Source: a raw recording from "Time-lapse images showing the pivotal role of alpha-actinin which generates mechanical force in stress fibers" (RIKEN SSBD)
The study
The authors deplete the actin crosslinker alpha-actinin in C2C12 myoblasts with an shRNA against all four isoforms and compare them with cells expressing a non-targeting shRNA. The dataset includes confocal movies of stress fibers, FRAP of GFP-actin and migration movies.

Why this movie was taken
It is one of a set of 4-hour single-cell migration recordings of knockdown and control cells on fibronectin-coated glass or soft gel, made so that conditions can be compared. This one shows live knockdown cells, seeded sparsely on a 2.3 kPa fibronectin-coated polyacrylamide gel and grown overnight. Grey is phase contrast (37 C, 5% CO2); there is no fluorescence, so neither alpha-actinin nor stress fibers are labelled. Single panel, 25 frames, 10 min apart, 0 to 240 min; 0.441 µm per pixel, field 353 x 265 µm. No stimulus or drug is recorded. One of 7 focal planes (2 µm apart) is shown throughout. Contrast is fixed, so bright halos can clip; drift and background are uncorrected. Whole-field brightness changes are probably instrumental, and stationary blurred rings or shading probably out-of-focus material or optics (both inferred).

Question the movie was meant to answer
How do alpha-actinin knockdown cells move and change shape on a soft substrate over 4 hours?

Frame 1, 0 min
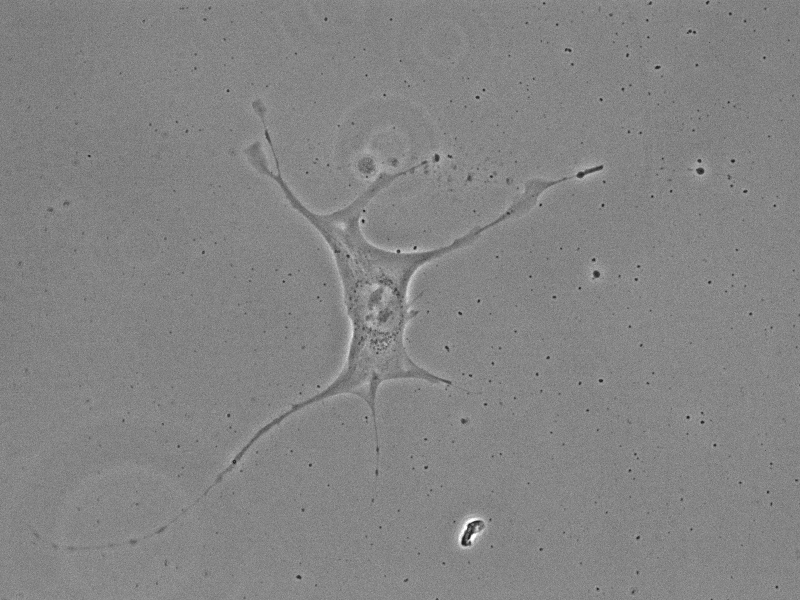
This lone C2C12 myoblast, a muscle precursor, is anchored at several distant points on the soft gel, and its body is stretched between them. Myoblasts normally crawl by extending actin-driven protrusions, gripping fibronectin through integrin adhesions, and using myosin II contraction to pull the body forward and release the rear. In other work, alpha-actinin crosslinks actin in stress fibers and helps link it to adhesions. The movie therefore asks how a cell depleted of it moves and changes shape on a substrate that offers little resistance.

The cell has no single broad leading lamella. Several slender arms leave a narrow body, and its smooth inward-curving edges suggest that cortical tension still acts between the attachment sites. Two arms on the upper side carry small flattened paddles, probably local sites of spreading. The opposite side trails a thin, beaded process well over 100 µm long, resembling a tail or retraction fiber that was slow to detach. This hints at a front toward the paddles, but one frame cannot establish direction.

The nucleus, with dark nucleoli, sits mid-body, ringed by granules that are probably vesicles or lipid droplets. The cell is spread and looks viable, without rounding or blebbing. Without a control here, its branched form cannot be attributed to the knockdown.

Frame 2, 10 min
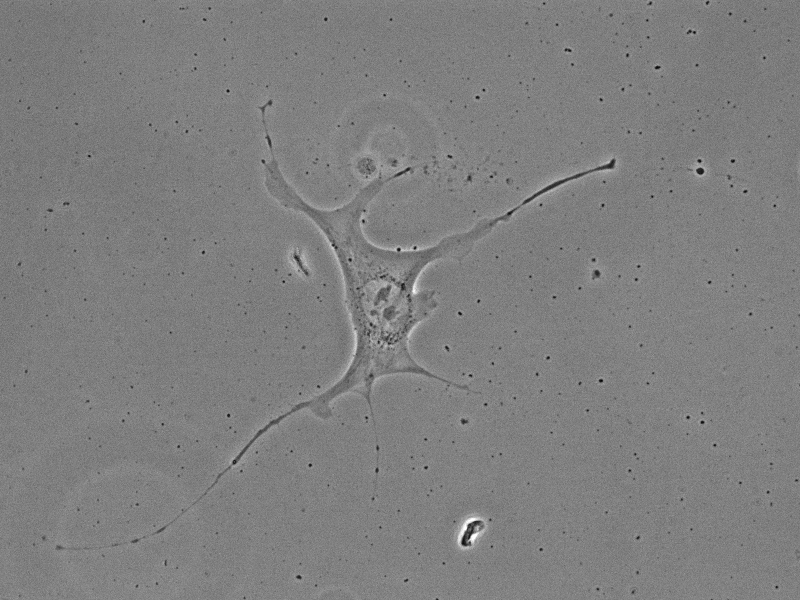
The cell is testing several directions at once instead of committing to one front. Small actin-driven sheets appear and collapse at separate sites while the long arms hold the body in place. Beside the nucleus, a few short spikes on the flank have become a ruffled lamella about 10 µm wide, and another small sheet has opened at the base of the long tail. Both terminal paddles on the forked arm have shrunk to thin tips, and spreading now lies closer to the body. The longest upper arm likewise has a narrow distal shaft and a broader sheet nearer the body, through either inward travel or collapse and new growth. This weakens my earlier idea that the paddles marked a front.

The middle upper arm and the visible tail end have each drawn back roughly 10 µm, probably by local adhesion release under contractile tension. The nucleus has shifted only a few micrometres toward the ruffling flank, so protrusion has not yet become clear migration.

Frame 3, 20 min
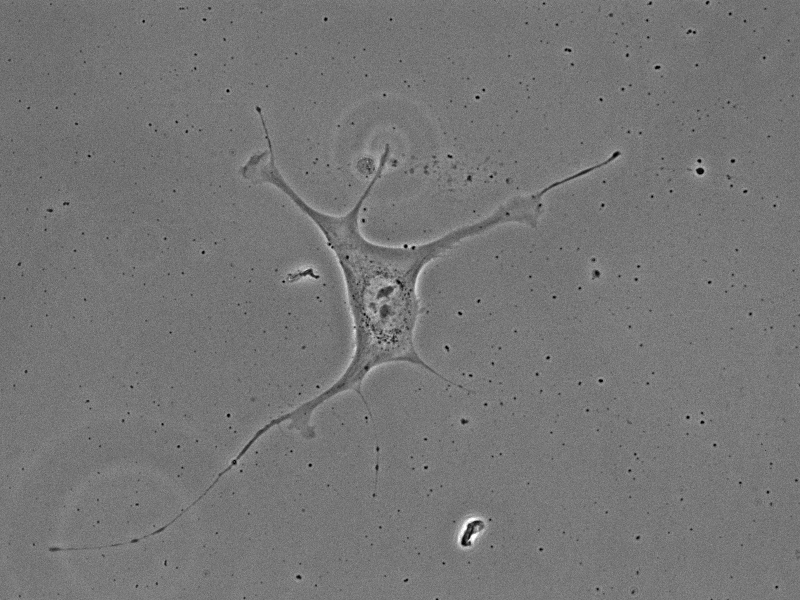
The cell's protrusive activity has moved out along its arms, while the flank next to the nucleus has failed as a front: its ruffled lamella has collapsed to a few short spikes. The sheet on the longest arm now lies about 25-30 µm farther out as a fan with a ragged edge. The sheet at the tail base has shifted roughly 10 µm outward, and the forked arm has opened a new paddle beside its thin distal fibre. Sheets moving outward on separate arms resemble the travelling actin waves described along neurites, though local collapse and regrowth could look the same at 10-min sampling. This weakens the inward-travel option I raised for the longest arm.

The middle upper arm has thinned and swung sideways with little loss of length, so its tip probably let go and gripped elsewhere. The lower body edge has drawn in several micrometres between thin fibres whose ends stay put, consistent with contraction against surviving adhesions. The nucleus has barely moved, so opposing arms still hold the body in place.

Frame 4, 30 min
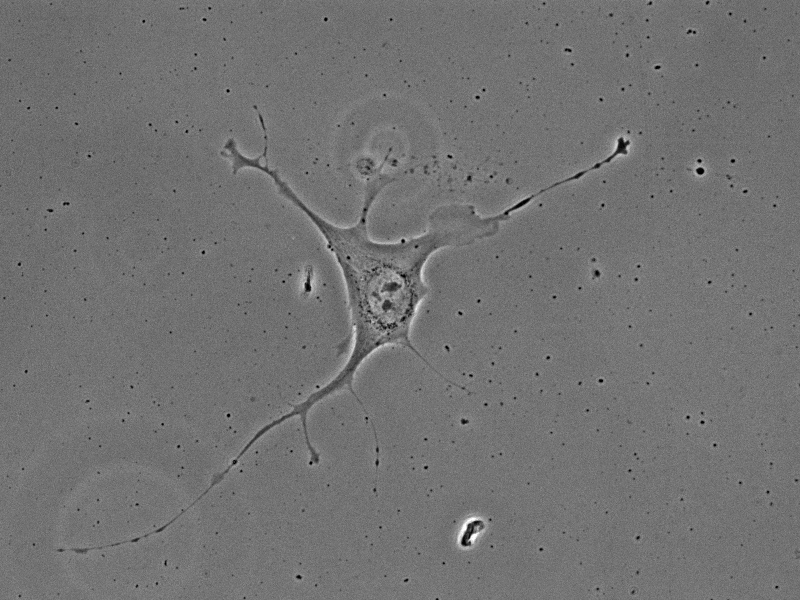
The cell is drawing its lower body edge in behind it and spreading again near the base of its upper arms, giving the first weak hint of a front-rear bias. The lower edge has retreated about 7-10 µm while its thin fibres keep their far ends, so this is probably contraction against surviving adhesions that leaves retraction fibres. The nucleus followed only about 3 µm, so the body is still held by opposing arms.

On the longest arm, the previous fan has shrunk to a thick, phase-dense segment, and a new lamella about 30 µm long has opened closer to the body. The arm's tip has also swollen. Successive actin waves could do this, but local collapse and regrowth now fits at least as well, so my travelling-wave reading is weakened. The forked arm's paddle has extended roughly 10 µm, and the middle arm has opened a sheet below its tip. Near the tail base, the sheet has narrowed into a longer, slender side branch.

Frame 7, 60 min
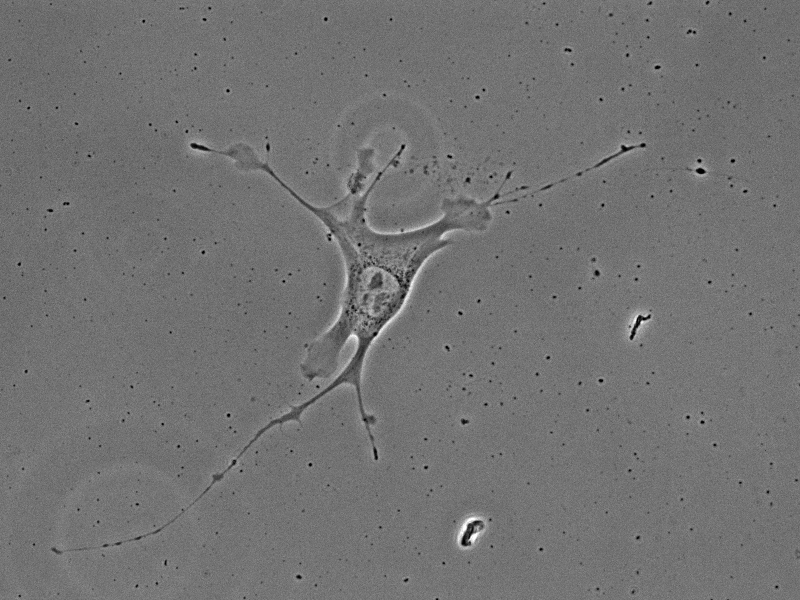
The cell is sending repeated spreading events out along its arms without committing its body to any of them. At 40 min a sheet swells at the base of the middle arm, and by 50 min one lies about 20-25 µm farther out, at the tip. One of the thin lower fibres fills from its base and then carries a paddle near its end. By 60 min both tips have thinned, and new sheets have opened closer to the body on the longest and forked arms. This outward order, about 2 µm/min, revives my travelling actin-wave reading, though 10-min gaps still permit regrowth.

The other lower fibre has let go, so the body edge there straightens under tension. Filling of its neighbour shows that not all these fibres were passive remnants. A new lamella, now roughly 25-30 µm long, grows beside the tail base, against the front-rear bias I suggested. The nucleus has shifted only about 5 µm toward that flank, and the tail still holds.

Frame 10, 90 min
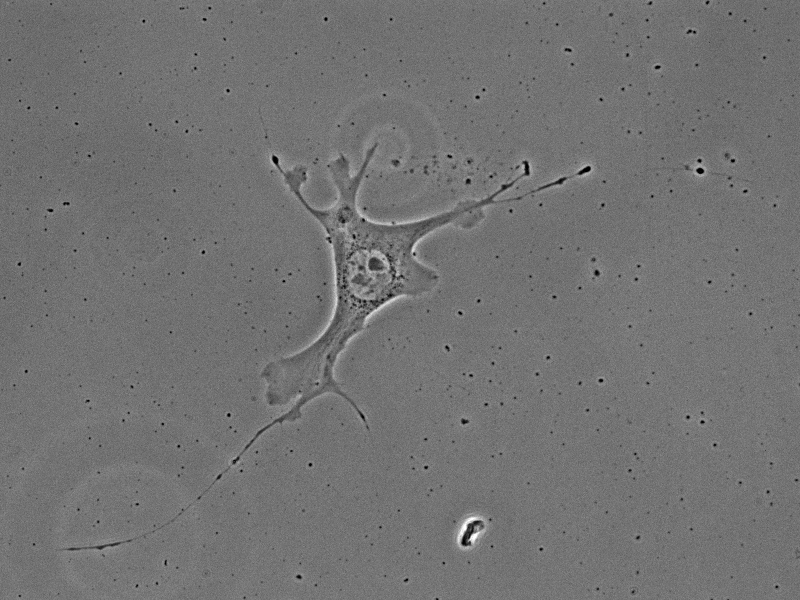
The cell is pulling in its far upper arms while spreading more closely around the body. The longest arm shortens steadily, about 25 µm in all, as gradual slippage would do. The forked arm's tip holds until 70 min, draws back about 13 µm by 80 min, then jumps roughly 25 µm by 90 min, which suggests adhesion release under stored tension. A hair-thin retraction fibre now runs from it along the line of the old side fork, so that minor attachment outlasted the main one.

The same inward pull carries cargo: a granular particle beside the middle arm, reached by a lamella at 60 min, is dragged about 12 µm to the arm's base by 70 min and stays there, probably by rearward actin flow or contraction. The longest arm's sheet travels outward about 20 µm by 70 min and condenses near the fork by 80 min, further supporting travelling actin waves.

The lamella beside the tail base meets the tail root by 70 min, closing the gap between them, then broadens and advances. On the opposite flank, a spike at 80 min becomes a lamella about 15 µm long by 90 min. The nucleus moves roughly 10 µm toward the upper arms, away from the tail-base lamella, so that protrusion is not yet pulling the body. The tail still holds; polarity remains unresolved.

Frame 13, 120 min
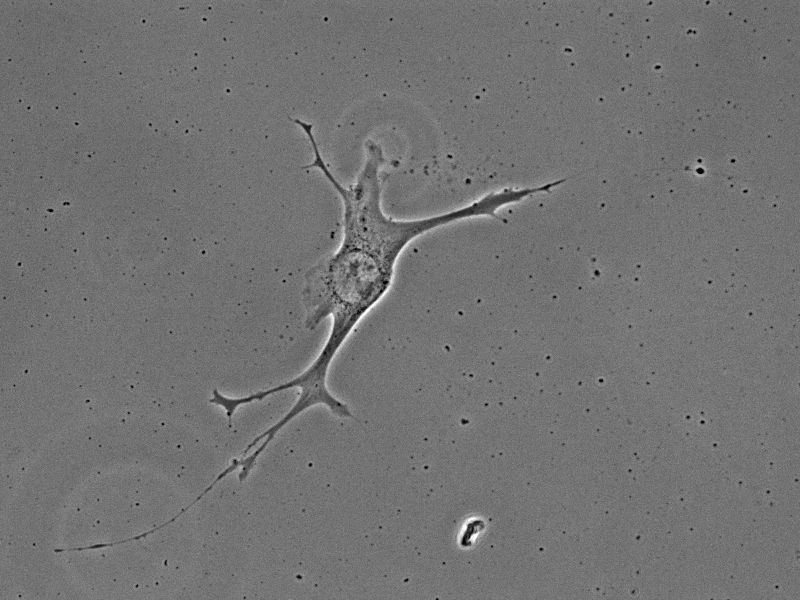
The cell keeps turning its sheets into arms instead of fronts. The flank lamella hooks at 100 min and is gone by 110 min, while a new one opens across the body from it and widens beside the nucleus by 120 min. The nucleus shifts about 6 µm toward it in the last 10 min, so this protrusion, or tension lost on the other flank, may be moving the body.

The tail-base lamella condenses into a slender arm with its paddle roughly 20-25 µm farther out, so it was a nascent branch rather than a front. A sheet on the tail advances about 30 µm over successive frames, the best support yet for travelling actin waves. The longest arm fills with a broad sheet at 110 min, then collapses to a dense shaft as its tip draws back about 10 µm, probably through contraction and slipping adhesions.

A middle branch extends outward while the retracting forked arm merges onto its stem, apparently leaving a side spur. The tail end still holds.

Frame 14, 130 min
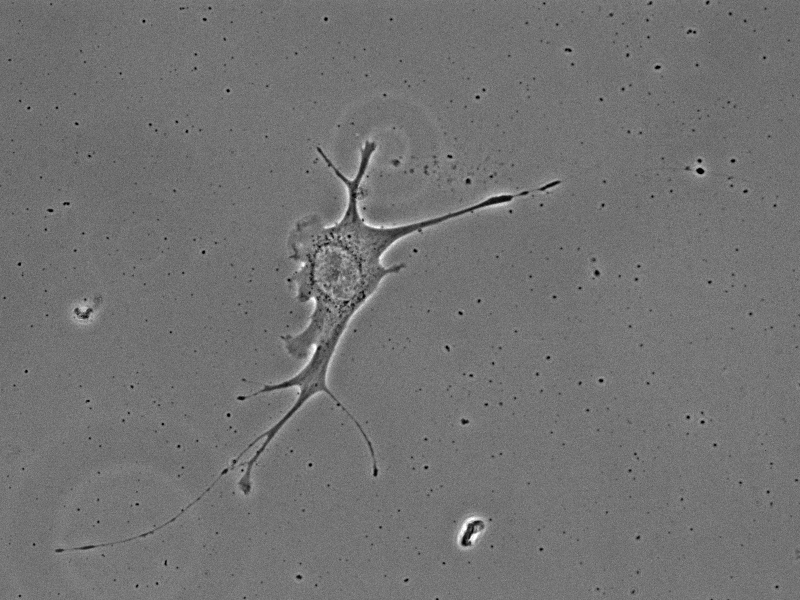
The cell's nucleus has changed while one flank protrudes, and the change probably marks entry into mitosis. The dark nucleoli, clear at 100 min and blurred at 120 min, have gone, leaving a round, evenly granular nucleus that still has a sharp outline. This would fit prophase, when processing factors leave the nucleolus early [PMC8823707] and chromatin condenses, although a shift in focus could hide nucleoli and no chromosomes are resolved.

The lamella beside the nucleus has become a series of ruffled lobes along roughly 60 µm of that side, its edge advancing about 6-7 µm. The nucleus moves another 8 µm or so the same way. This strengthens the case that the flank pulls the body, although contraction within the arms could also shift it.

The upper arms probably contract at the same time: the middle arm's broad stem condenses with its tip held, the forked arm draws back about 17 µm, and the longest arm narrows into a dense swelling with a beaded end.

Branching continues elsewhere. A small sheet near the tail base travels about 30 µm outward, leaving a thin curved shaft, as a travelling actin wave would, while its neighbouring branch retracts about 12 µm. A new 10 µm protrusion opposes the lamella, and the tail end still holds, so polarity remains provisional.

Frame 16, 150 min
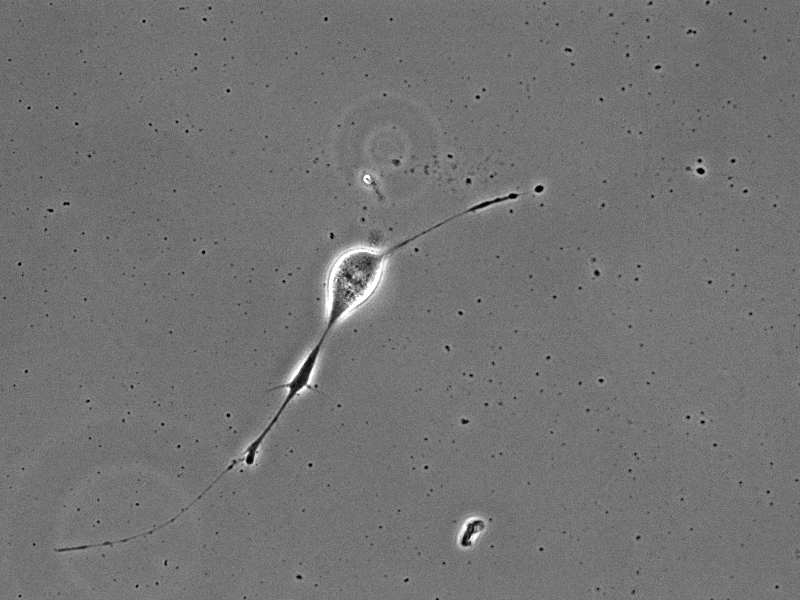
The cell has abandoned spreading and is rounding up, most likely for mitosis, since its nucleoli had already gone at 130 min. By 140 min the lobed lamella beside the nucleus has disappeared, the side branches are shortening, and the nucleus has lost its outline and ring of granules, as nuclear envelope breakdown would do. By 150 min the body is a compact teardrop about 25 µm wide with a strong phase halo, showing that it has thickened. In other cells, the mitotic kinase Cdk1 triggers disassembly of integrin adhesions and so permits rounding [PMC9106588], while cortical myosin tension and osmotic pressure round the body. Contractile collapse or stress could look similar, though no blebbing appears; neither chromosomes nor a spindle can be made out, and thickness alone could hide the nucleus.

The middle arm withdraws completely (the bright object nearby is probably drifting debris), while the longest arm and tail persist as an axial tether. The last local spreading, a paddle on the tail at 140 min, collapses to a dense knob. The body has shifted several micrometres away from the lost lamella, so the polarity I proposed at 130 min was transient.

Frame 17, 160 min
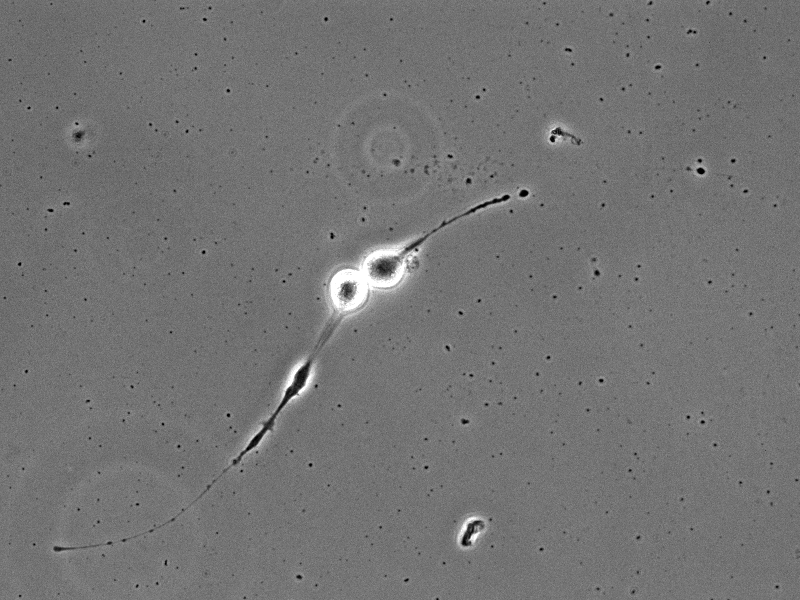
The myoblast has divided, so the rounding was mitotic and not collapse or stress. Within one interval, the teardrop body has become two similar round daughters about 19 µm apart, with a deep cleft between them. This implies that chromosomes separated and an actomyosin ring constricted the middle, though neither is resolved here. The daughters probably still share a thin bridge hidden by their halos, so abscission cannot be judged.

The division axis lies roughly along the line of the two surviving processes, and each daughter inherits one. In other cells, interphase adhesion geometry can orient the spindle through the retraction fibres [PMC4910015], which would fit; cells can also find their old long axis without such local cues [PMC7521479]. The upper arm's tip and its detached-looking bead draw in about 3-7 µm, while the tail end still holds and the tail near its daughter looks like several pale parallel strands.

Alpha-actinin is one of the actin-bundling proteins found in cytokinetic rings [PMC10046292]; this movie shows that division proceeds in a knockdown cell, but not whether the furrow is altered. The loss of protrusions from 140 min therefore reflects mitosis, not failed migration.

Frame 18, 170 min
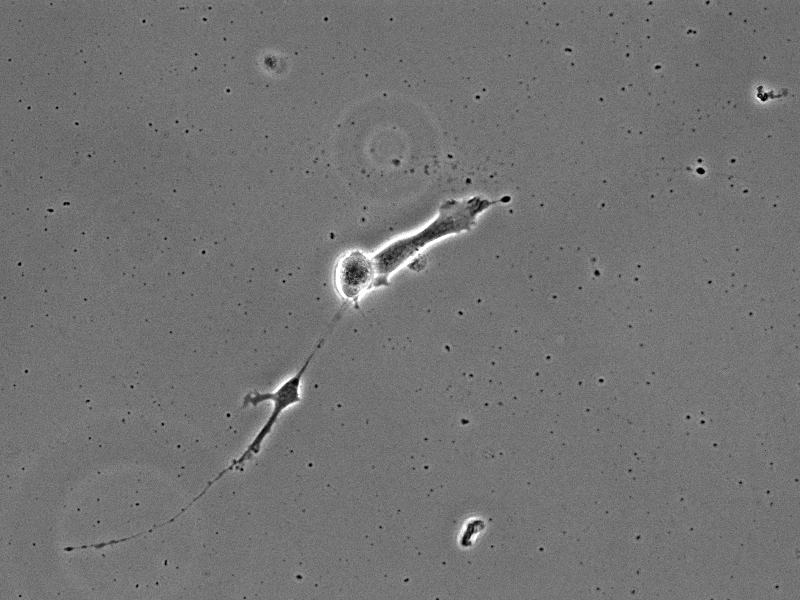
The daughters are leaving mitosis and respreading, but unequally. The upper daughter has poured along its inherited arm, changing from a round cell into a strap about 55-60 µm long with a ruffled, flattened front. As mitotic Cdk1 activity falls, cells generally rebuild adhesions and restart actin-driven protrusion; here the retained arm probably provides a ready-made adhesive track. The terminal bead draws in about 8 µm and now shows a thin tether, so it was probably never detached.

The lower daughter stays round, though its weaker halo and short basal spikes suggest that flattening has begun. It shifts about 8 µm toward its sister, perhaps pulled through a remaining bridge; abscission is still hidden where they touch.

Its tail has also reactivated: the dense spindle-shaped swelling at the old branch point opens into an angular sheet, and a side branch about 20 µm long fills the path of one drawn in during rounding. Protrusion can therefore restart far from the body, perhaps along a leftover thread. The strands joining the tail to this daughter have thinned. The dense far end draws in about 4 µm, by slipping or by pulling its contents back from a held tip.

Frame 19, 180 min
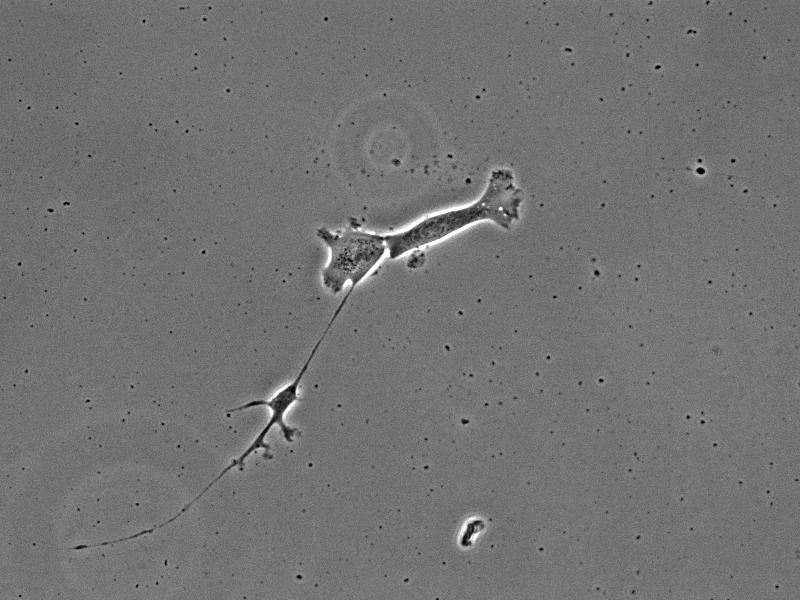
Both daughters have now respread, so the lag at 170 min was a delay in the lower one and not a failure to exit mitosis. The lower daughter has lost its round shape and strong halo, flattening into a polygon about 30 µm across with ruffled lamellae at several corners. Concave edges between them suggest that contractile tension is back. The upper daughter is more polarized: its front has become a fan about 25 µm wide that engulfs the terminal bead, and its rear has moved several micrometres the same way. Phase-bright spots in the fan are probably macropinosomes taken up by ruffling.

The daughters thus spread mainly away from each other, narrowing their contact to a pinched junction. This traction may help stretch a bridge, but abscission is unresolved.

The lower daughter's tail is now a single straight thread, and two new side branches sprout beyond its swelling while the older one thins and lengthens. The dense material at the tail's far end draws in another 4 µm or so. A faint trace apparently still reaches its former tip, so this looks more like contents pulling back than a grip that slips.

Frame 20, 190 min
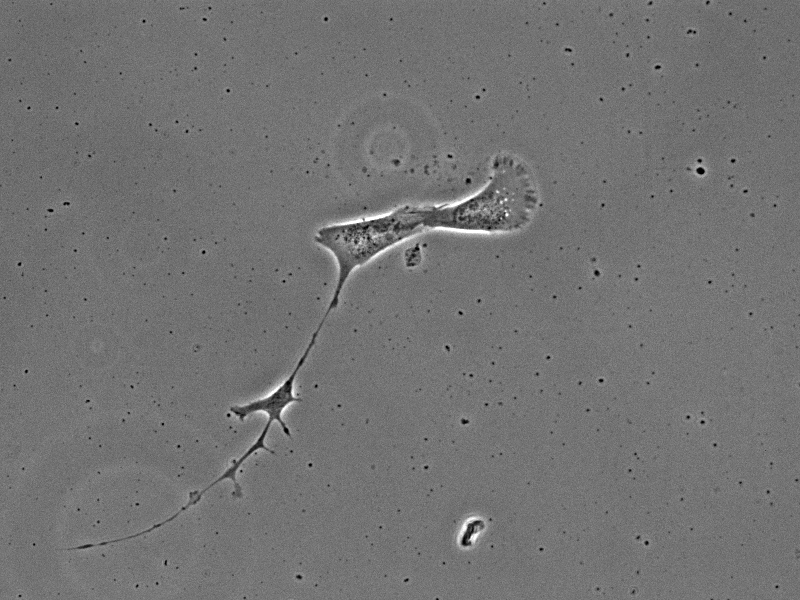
The upper daughter now shows the clearest front-led migration of the movie: a smooth, crescent-shaped lamella leads, and the cell body follows. Its fan widens to about 35 µm and advances about 8 µm, while the granular cell body moves roughly 20 µm forward into it. The strap behind narrows to a dense neck, so myosin contraction is probably drawing the rear forward. More phase-bright vesicles gather behind the ruffled edge, consistent with continued macropinocytosis.

The lower daughter has reversed its bias. Its outer lamellae collapse, leaving one pointed corner, and the body shifts about 11 µm toward its sister. A thin sheet with parallel streaks now covers the former pinched junction, so the mutual separation I described at 180 min was brief. It could be crawling after its sister or being towed through a bridge; the overlap still hides abscission.

This daughter also refills the tail root into a cone, possibly launching another outward wave. Branches farther along keep remodelling. The dense bead near the far end draws in a few more micrometres, trailing a faint thread toward the old tip.

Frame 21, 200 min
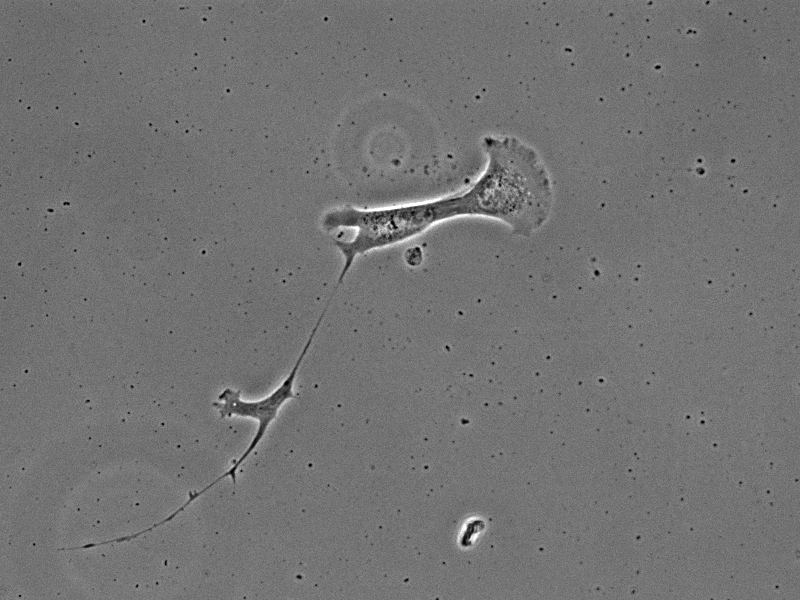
The two daughters now move in tandem, the upper one leading and the lower one keeping pace. The upper daughter broadens its lamella to about 45 µm and advances it about 6 µm, while its granular body moves roughly 12 µm forward. The lower daughter's body travels about 10 µm the same way, so their spacing stays near 50 µm. The streaked junction has become a smooth, tapered neck, consistent with towing under tension, though following by its own crawling remains possible. No boundary is resolved, so abscission is still uncertain.

The lower daughter's rear edge is hollowed out between a blunt lobe and the tail root, probably because the margin contracts while both sites stay attached. Most phase-bright vesicles in the leader have faded, as shrinking macropinosomes would, although focus could contribute.

The tail-root cone has shortened and its thread thinned, so the wave I anticipated at 190 min is not evident. Farther out, one branch still ruffles and extends about 7 µm, while a neighbouring spur disappears.

